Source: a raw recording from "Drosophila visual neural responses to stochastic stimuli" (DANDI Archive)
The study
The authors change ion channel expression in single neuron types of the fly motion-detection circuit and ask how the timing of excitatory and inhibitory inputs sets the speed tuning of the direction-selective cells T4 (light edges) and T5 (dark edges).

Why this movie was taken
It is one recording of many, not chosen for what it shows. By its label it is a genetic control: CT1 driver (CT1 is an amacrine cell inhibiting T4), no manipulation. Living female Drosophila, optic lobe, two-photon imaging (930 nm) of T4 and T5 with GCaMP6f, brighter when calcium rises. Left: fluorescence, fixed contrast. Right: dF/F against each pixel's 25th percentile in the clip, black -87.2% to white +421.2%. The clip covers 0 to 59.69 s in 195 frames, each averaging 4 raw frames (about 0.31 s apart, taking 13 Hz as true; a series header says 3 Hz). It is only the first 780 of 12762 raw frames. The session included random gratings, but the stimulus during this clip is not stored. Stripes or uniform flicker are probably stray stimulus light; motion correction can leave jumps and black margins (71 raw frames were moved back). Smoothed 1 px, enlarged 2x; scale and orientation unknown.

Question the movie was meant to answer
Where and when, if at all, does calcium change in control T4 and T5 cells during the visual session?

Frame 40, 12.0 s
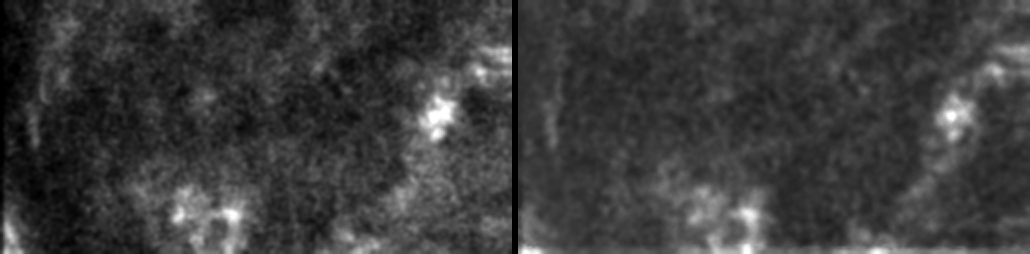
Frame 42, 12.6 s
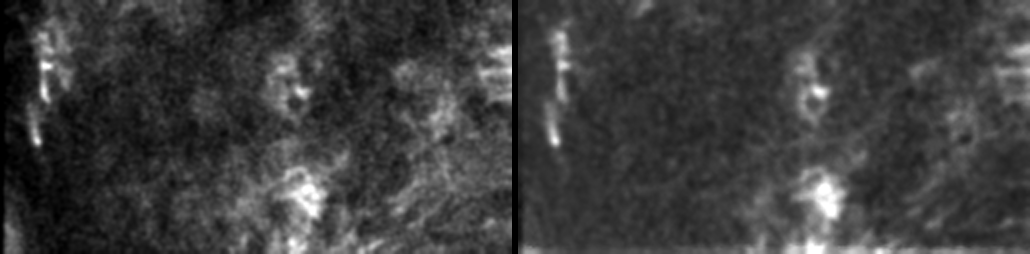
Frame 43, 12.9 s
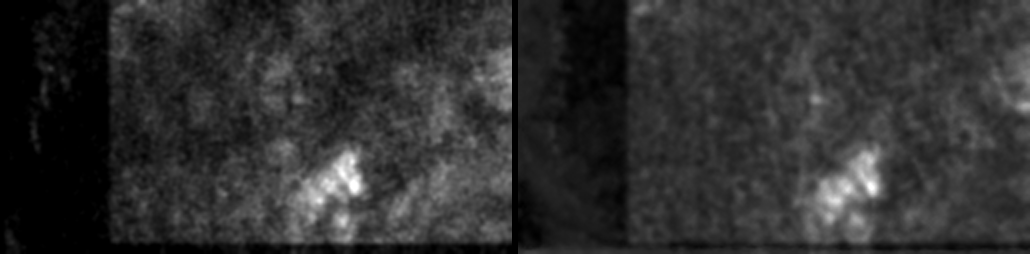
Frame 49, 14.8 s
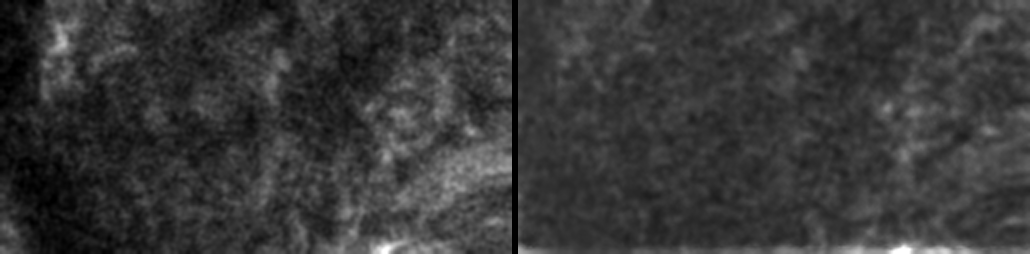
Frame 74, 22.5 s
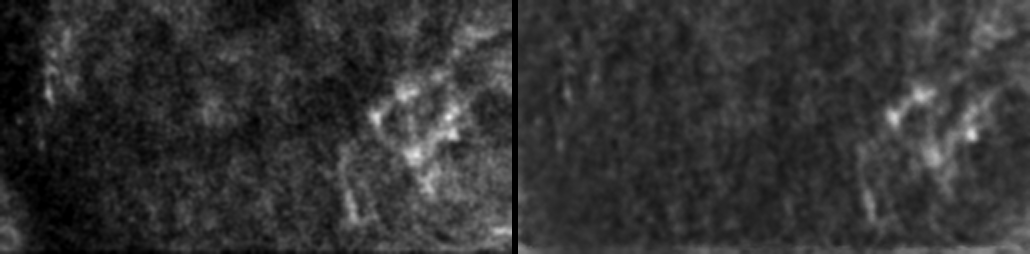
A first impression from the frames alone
Processes at a wave's destination become active before the wave arrives. Seen: the oblique strip is raised from 9.2 s and its cluster until about 12 s, near where the first wave ends at 13.5 s. The ring is raised from 21.8 s, where the second wave ends at 25.5 s. In the reversed waves an arched band on the destination side is raised at 34.5 s, before the front reaches that side at 35.1-35.7 s, and an arched process there is active at 45.5 s, before 47.4-48.0 s. Four crossings share this lead of roughly 1-3 s, and it is not explained by one front passing along one map. Inference: the plane may cut two compartments or layers with differently oriented maps (the inner chiasm inverts one axis of the map, established knowledge), other direction subtypes may answer stimulus onset, or a preceding stimulus slot may drive these cells.

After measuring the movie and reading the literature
Patch lights before wave in motion cells
In a fly's motion-detecting cells, a patch on one side lights up before a wave of activity crosses from the other side in two of four crossings; it probably answers an earlier part of the same unseen stimulus, but this could not be tested.

T4 and T5 cells report moving edges, and their processes form maps of visual space, so an edge should sweep a band of calcium through them. Four sweeps are plain here, two in each direction, at 160-210 display px/s.

The cause of what follows is untested: the stimulus is not stored, and no receptive field, layer or compartment was measured.

Tissue on the far side is lit early in two of four crossings. In the first, an oblique strip begins at 9.2-9.5 s; the wave starts on the opposite side at 11.4 s and arrives at 12.9-13.5 s. In the second, a ring begins at about 22 s, before a wave that starts at 23.7 s. The strip's pattern returns once, 48.5 s later (r 0.50). The reversed crossings support the claim poorly: the third has a lead of 0.6-0.9 s, and the fourth a one-frame rise at the wave's own start, plus a spot already lit. Black margins hide the far left soon afterwards.

Are the early cells the ones the wave later reaches? In the first crossing, no: 0 of 34 bins, and the strip is at baseline when the wave arrives. In the second, 21 of 64 bins are shared, and the ring's bins also respond briefly to both reversed waves. That count goes against a general "separate tissue" rule, and I keep it for the first crossing only. A sweep-like onset gradient is clear in one of three early events; the repeat of the strip barely shows it and the ring does not.

In five other flies, waves fall at similar times by eye, one second wave unclear, but an early right-hand patch is clear in only one. I dropped an earlier idea that one 12 s timetable explains every onset, because in the reversed crossings the right-hand onset is the wave itself.

The optic lobe offers ordinary reasons for mixed timing in one plane: four direction layers, dendrites elsewhere (PMC7069908) and an axis inverted between medulla and lobula (PMC6797552). I favour other processes with different receptive fields or directions, about 55%; an onset response is about 30%. Anticipation by the same cells is about 6%, left open by the ring.

Averaging four raw frames, some shifted, limits timing to 0.3 s and may affect the fourth crossing, but is unlikely to create a 2 s lead. The source paper could not be opened. The nearest paper opened, PMC5047565, maps T4/T5 terminals by direction without timing. What is left as new is small.

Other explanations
(a) Onset response to luminance or pattern at epoch start, about 30%: for - w2 starts within 22.2-22.8 s with no gradient, w5 almost none, w4's one-frame rise; against - w1 spreads over about 2 s, and T4/T5 controls hardly responded to full-field flashes in PMC13211874. Not testable: stimulus not stored. (b) Previous stimulus slot, about 5%: against - 0 persistent bins at 5-8.8 s before w1; for - the (210,52) spot before w4, and main-clip automatic onset for epoch 4 at 43.1 s. (c) Motion-correction, averaging or display artefact, about 4%: against - small residuals, one repeat of w1; for - the frames just before w1 (29, 30) are shifted 8-9 px and frames around 72-73 show a darkened left margin. (d) Same cells active before the front (anticipation or priming), about 6%: against - 0/34 in w1; for - 21/64 in w2, sustained mean z 3.8-4.8 from 24.0 s through wave arrival at 25.2 s apart from a dip to 3.6.

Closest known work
Nearest opened: PMC5047565, T4/T5 terminals in the lobula plate form topographic maps for cardinal directions; same cells and two-photon method, but maps averaged over stimulation, no moving front or lead. Left as new: only the order of a patch and a wave in one plane, 2 of 4 crossings, cause unknown. Also opened: PMC7069908, four subtypes in four lobula plate layers, dendrites in medulla layer 10 and lobula, no lead; PMC6797552, anteroposterior axis inverted between medulla and lobula, anatomy only; PMC13211874, T4/T5 hardly respond to full-field flashes in controls; PMC5582866, retinotopic neuropils, single columns.

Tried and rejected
Dropped after checking: that right-hand onsets follow one 12 s timetable whatever the direction. Onsets at about 9.2, 21.8, 33.2, 45.5 and 57.5 s were picked for a region, not the same cells; in w3/w4 they are the wave's own start, so they do not count independently. The automatic onset detector did not confirm it cleanly: main 9.5, 22.2, 33.2, 43.1, 57.8 s; 15982407 first at 7.7 s at x=36 and 20.6 s at x=283. Early bins of w1 and w2 overlap 35 of 130 (8.4 expected), so partly but not wholly the same.
Automatic early-site counts for w4 (104 bins) include activity from 43.4 s; w3 gave 13. Mean duration of early sites was only modestly longer than wave sites: 0.73 vs 0.53 s (w1), 1.15 vs 0.69 s (w2), 0.66 vs 0.59 (w3), 0.59 vs 0.61 (w4).
Whole-field early counts did not beat quiet in 15982809 epoch 1 (7 vs 62). Dark-corner luminance inconclusive. First batch run of other movies failed, redone.
Not run: bin-overlap test in 15982407, overlap at other thresholds or smaller bins, wave fits in other movies. Overlap window in w1 began at 13.2 s, so 12.9 s arrivals were not counted.
Projection/excerpt: each frame averages 4 raw frames, some shifted and blacked out, which can blur or dim a patch and limits timing to about 0.3 s; this cannot easily make a 2 s lead but could make w4's one-frame rise. Only 60 s of a longer session was seen, so w1 repeats once. A single plane may mix layers.

